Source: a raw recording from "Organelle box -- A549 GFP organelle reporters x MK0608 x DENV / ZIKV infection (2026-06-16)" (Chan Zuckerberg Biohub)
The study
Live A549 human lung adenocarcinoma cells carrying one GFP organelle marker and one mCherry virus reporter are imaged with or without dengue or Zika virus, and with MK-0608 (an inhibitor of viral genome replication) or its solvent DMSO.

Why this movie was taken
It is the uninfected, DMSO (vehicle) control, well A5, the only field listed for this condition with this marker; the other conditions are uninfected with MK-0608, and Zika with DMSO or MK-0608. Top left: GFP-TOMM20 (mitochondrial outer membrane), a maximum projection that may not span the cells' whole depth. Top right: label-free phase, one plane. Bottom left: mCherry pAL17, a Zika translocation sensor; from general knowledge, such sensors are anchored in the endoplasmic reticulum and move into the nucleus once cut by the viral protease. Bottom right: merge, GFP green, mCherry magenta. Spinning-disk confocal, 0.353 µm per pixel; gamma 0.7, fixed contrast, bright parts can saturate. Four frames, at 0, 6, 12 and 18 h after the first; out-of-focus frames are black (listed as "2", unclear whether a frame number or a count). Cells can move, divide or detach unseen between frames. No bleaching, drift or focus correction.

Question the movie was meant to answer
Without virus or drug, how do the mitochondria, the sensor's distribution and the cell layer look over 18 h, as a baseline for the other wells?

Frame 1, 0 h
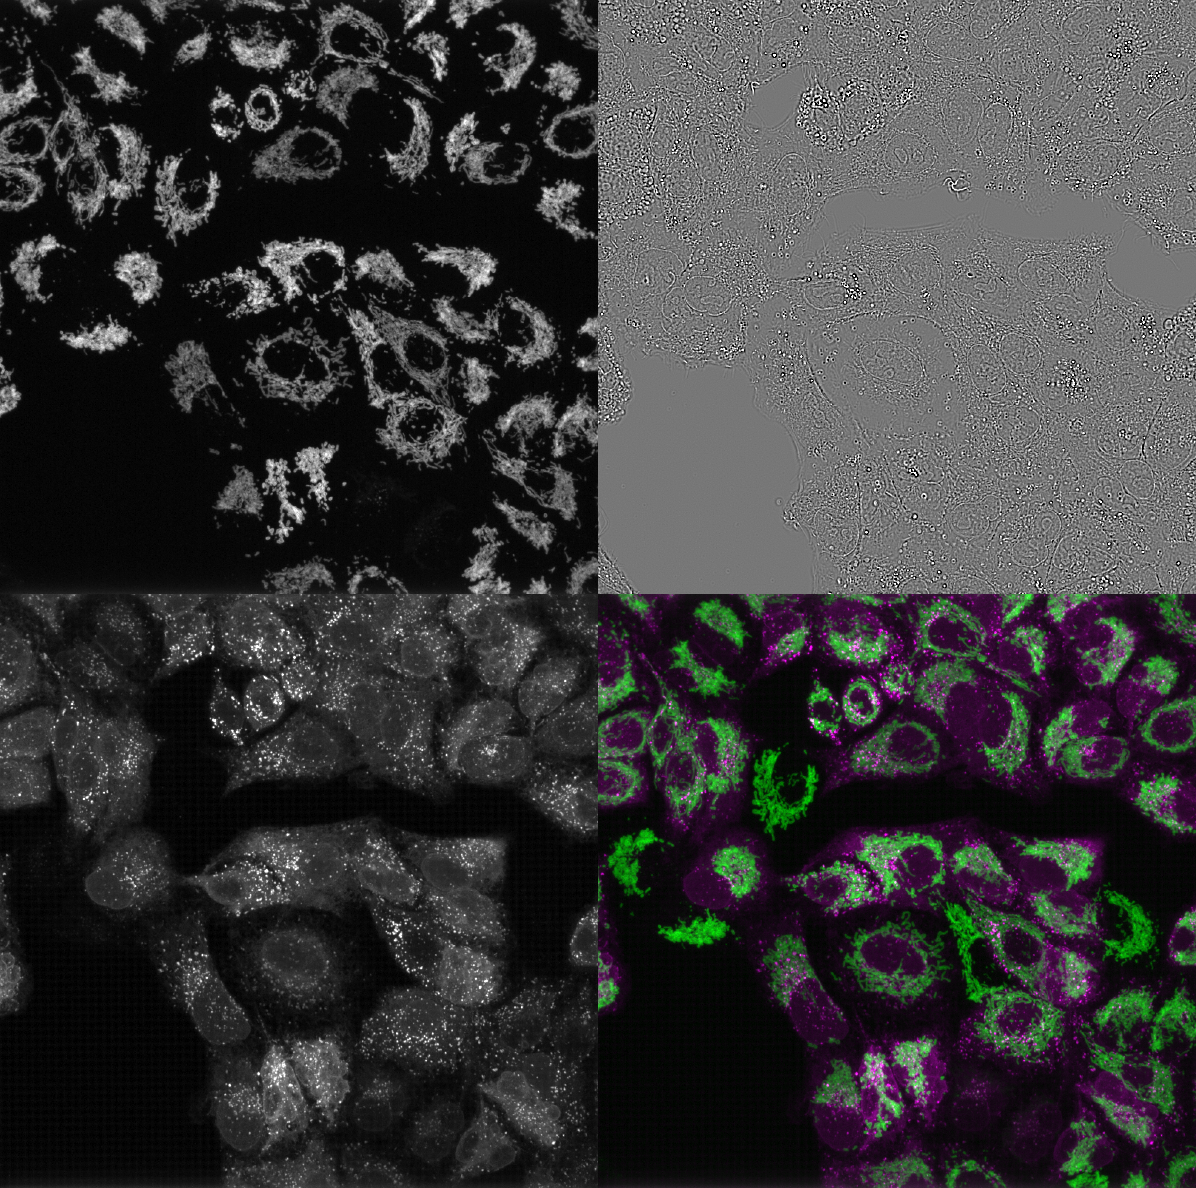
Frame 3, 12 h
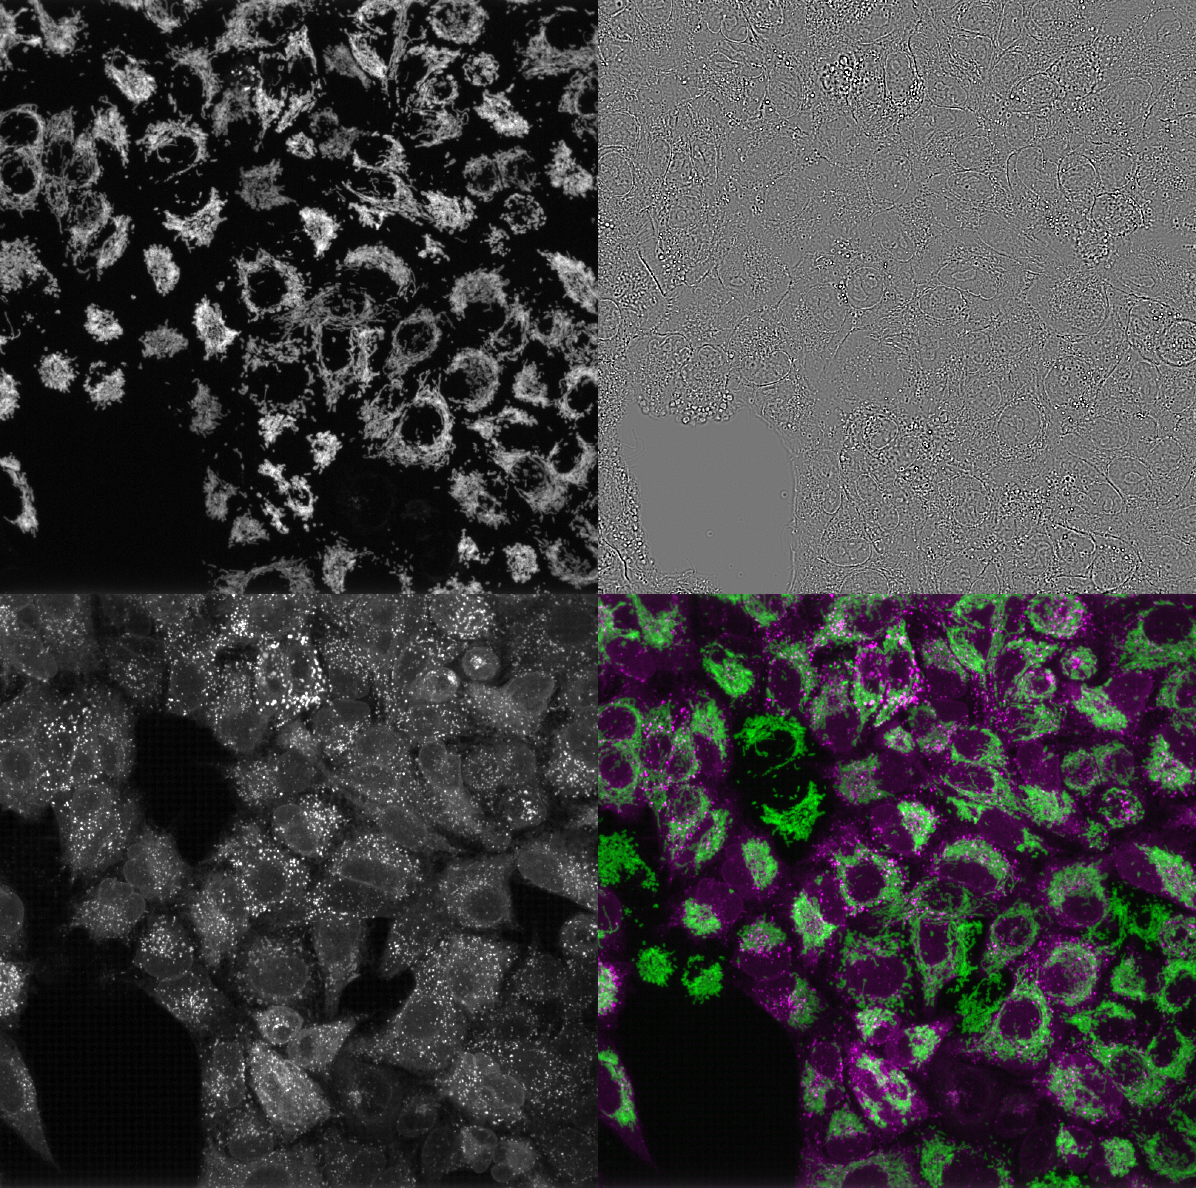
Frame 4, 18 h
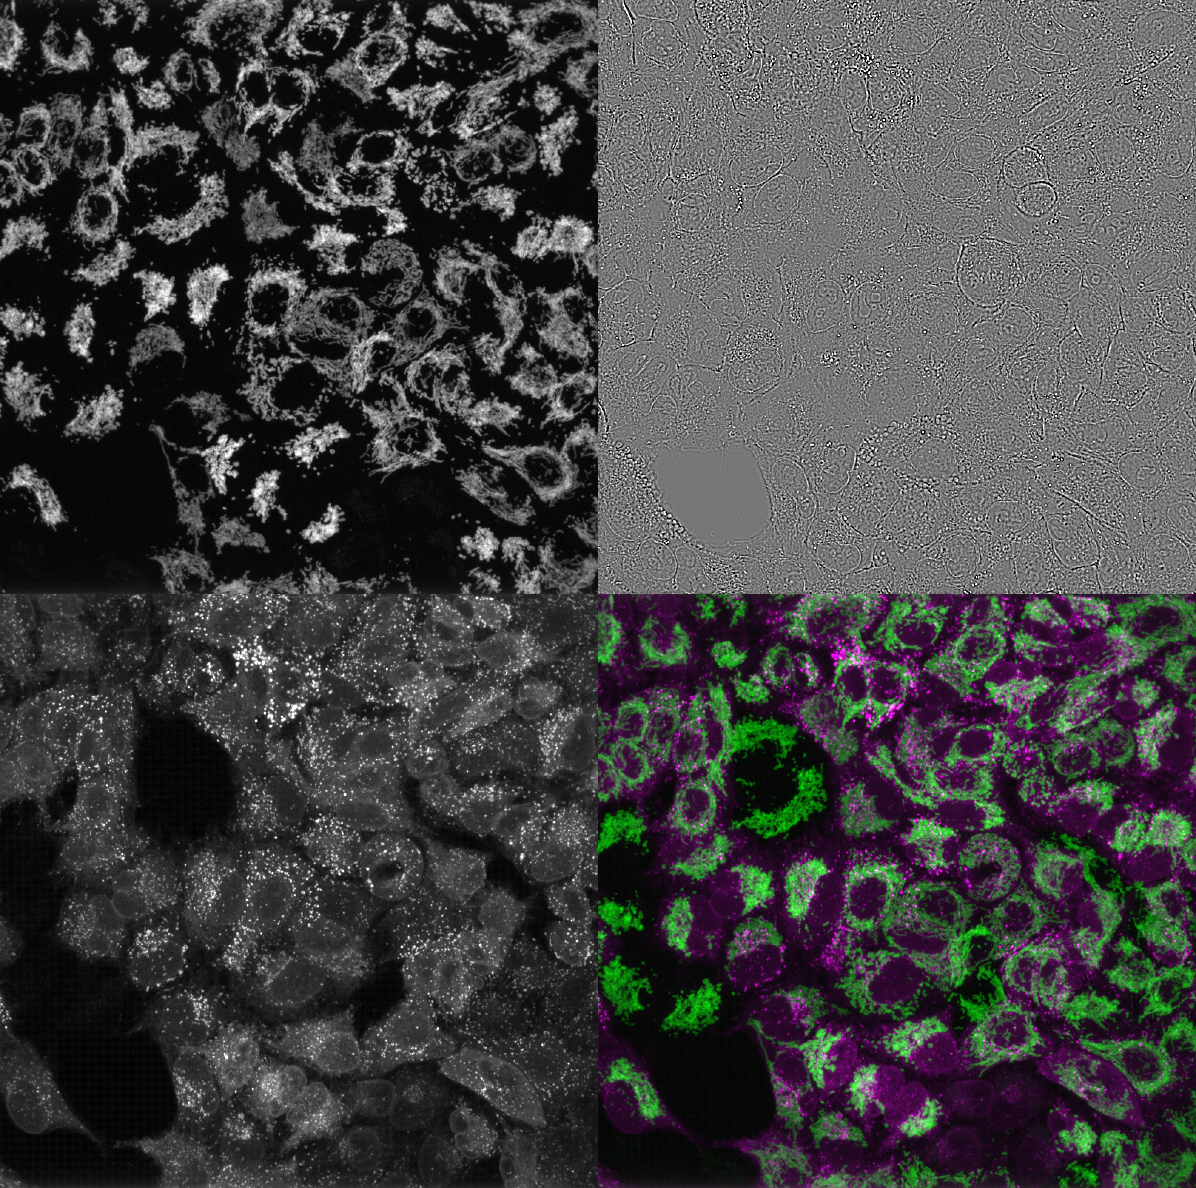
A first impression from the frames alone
Thick, clumped mitochondria and the brightest diffuse sensor occur in the same cells at 0, 12 and 18 h. Frames: at 0 h two cells here have coarse, bright, clumped mitochondria instead of fine tubules, and the same place has some of the brightest diffuse sensor. At 12 and 18 h the same neighbourhood again pairs clumpy mitochondria with bright sensor, and more small clumped profiles are present. Established: overloading the ER with a membrane protein can cause ER stress, and excess outer-membrane import receptor can cluster mitochondria. Inference: this may be one family of high-expressing cells whose altered mitochondria are inherited. Such a reporter-load effect would be a virus-free confounder when judging mitochondrial damage in Zika wells. Identity was not tracked between frames, and greater cell thickness could brighten both signals.

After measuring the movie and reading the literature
Neighbouring uninfected cells share clumped mitochondria, bright reporters
In one uninfected field, two neighbouring cells, later about four, have short, swollen, clumped mitochondria and unusually strong green and red reporters, but in another field similar mitochondria occur with ordinary red signal, and what causes the clumping is untested.

Tests that would settle this cannot be run here: cell tracking through the black 6 h frame, thickness correction from the z stack, ER-stress staining and untagged control cells. So inheritance and cause stay open, and my automatic shape measures failed on visible cases.

What is seen is solid. Two cells beside the cell-free gap at 0 h have short, swollen, partly ring-like mitochondria in clumps, while neighbours have fine rods or tubules. About four such clumps are present at 12 h and four such cells at 18 h, all spread rather than rounded. They also carry strong sensor. In 11 of 11 region measurements over three frames, TOMM20 is at or above the 83rd and diffuse sensor at or above the 90th percentile of the field. The sensor excess falls from 2.2-2.7 to 1.3-1.8 times the median. Two cells becoming four fits one division each, but nobody watched it.

Does the sensor explain it? The evidence is mixed. Two neighbouring B5_1 cells repeat the pairing. In B5_4, 14 of 14 chosen measurements of coarse cells, about three to five cells, have ordinary sensor (27th to 66th percentile) and high TOMM20 (80th to 100th); I chose them partly because they were bright. The spindle cell with the strongest sensor there has fine mitochondria. So bright sensor is not required, and is not sufficient.

A less biased check used 144 random tiles scored by eye for shape. Coarse shape was commoner at high TOMM20 (12 of 37 against 11 of 107) than at high sensor (8 of 35 against 15 of 109). Yet in the top tenth both reporters were linked equally (8 of 20 and 8 of 21), and the eight most extreme tiles leaned to the sensor. Cells high in TOMM20 only were coarse in 6 of 21, cells high in sensor only in 2 of 19: too few to separate them. Most bright cells are not coarse, and about half of coarse cells are not bright.

The maximum projection could have produced part of the brightness link, because piled mitochondria add up in each pixel. It does not explain the round shape of single peripheral mitochondria. The three B5 fields are one drug-treated well.

No paper accompanies the data. The nearest paper I opened shows a different outer-membrane protein fragmenting and clustering mitochondria, while its sibling isoform does not. What remains here is an uncontrolled example in a reporter line: a reason to record both reporter levels per cell before calling mitochondrial damage in Zika wells, not evidence of a mechanism.

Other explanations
1. Sensor/ER load causes the clumping: about 0.15. For: index group, B5_1 cells, and the top-decile result (8 of 21). Against: B5_4 coarse cells with sensor p27-66; a spindle cell in B5_4 at p97-100 sensor with fine mitochondria; sensor-width r averages 0.03, -0.05 after removing TOMM20, but that width test failed its positive control and carries almost no weight. 2. Intrinsic state or clone that raises general expression and alters mitochondria: about 0.3; overlaps the best explanation (PMC3001896, abstract only). 3. Thickness, piling and maximum projection: about 0.2 for the brightness pairing. Clumped or swollen mitochondria give more membrane per projected pixel, so shape can raise apparent TOMM20. It could not by itself make the rounded, separate peripheral mitochondria seen in checks, and it does not explain bright TOMM20 with ordinary sensor. 4. Mitosis or early death: 0.05; cells stay spread. 5. Display, focus or drift artefact: under 0.05; neighbours are sharp and fine.

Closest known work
Nearest opened: PMC2778554 (passages). DMPK A, a tail-anchored outer-membrane protein, fragments and clusters mitochondria; the authors name similar effects of other overexpressed outer-membrane proteins. Same look; differs in protein and transient expression, and its isoform DMPK C had no effect. Left as new here: only an uncontrolled example in an uninfected GFP-TOMM20/pAL17 A549 line, with clustering of like cells. Also opened as passages: PMC9707766 (overexpressed mCherry-TOM20, lysosomal routing; no clumping by TOM20 alone in the passages read), PMC8301041 (natural Tom20 gradients after division in Vero cells), PMC9640912 (similar ER-anchored dengue reporter, mitochondria not examined). Not opened: PMC3001896 (abstract), PMC9568670 (abstract). Recalled but not found: an older report of mitochondrial aggregation by overexpressed human Tom20 (searches 21, 26, 28).

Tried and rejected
Automatic shape measures (fine-scale energy ratio, Hessian blobness, width, skeleton length) did not reliably find cells obvious by eye, so neither their positive TOMM20 correlation (15 of 15 uninfected frames, mean r 0.39) nor their null sensor correlation is used as evidence. Dimming plus noise moved width the opposite way (1.76 to 1.80), so brightness alone does not make that correlation, but crowding could. Sensor-poor regions (209 of 1100) had width 1.80 versus 1.77: no difference, same weak measure. Visual scoring was done before reading intensities but after I had seen whole fields, and neighbours' brightness shows in tiles; it was not repeated by a second scorer. Added after review: the cross-tabulation in a check, which weakened my earlier claim that TOMM20 clearly beats sensor. One call stopped on a coding error and was rerun (25, 31). Not possible here: lineage tracking through the black 6 h frame, thickness normalisation from z stacks, dye-stained untagged cells, ER-stress markers.

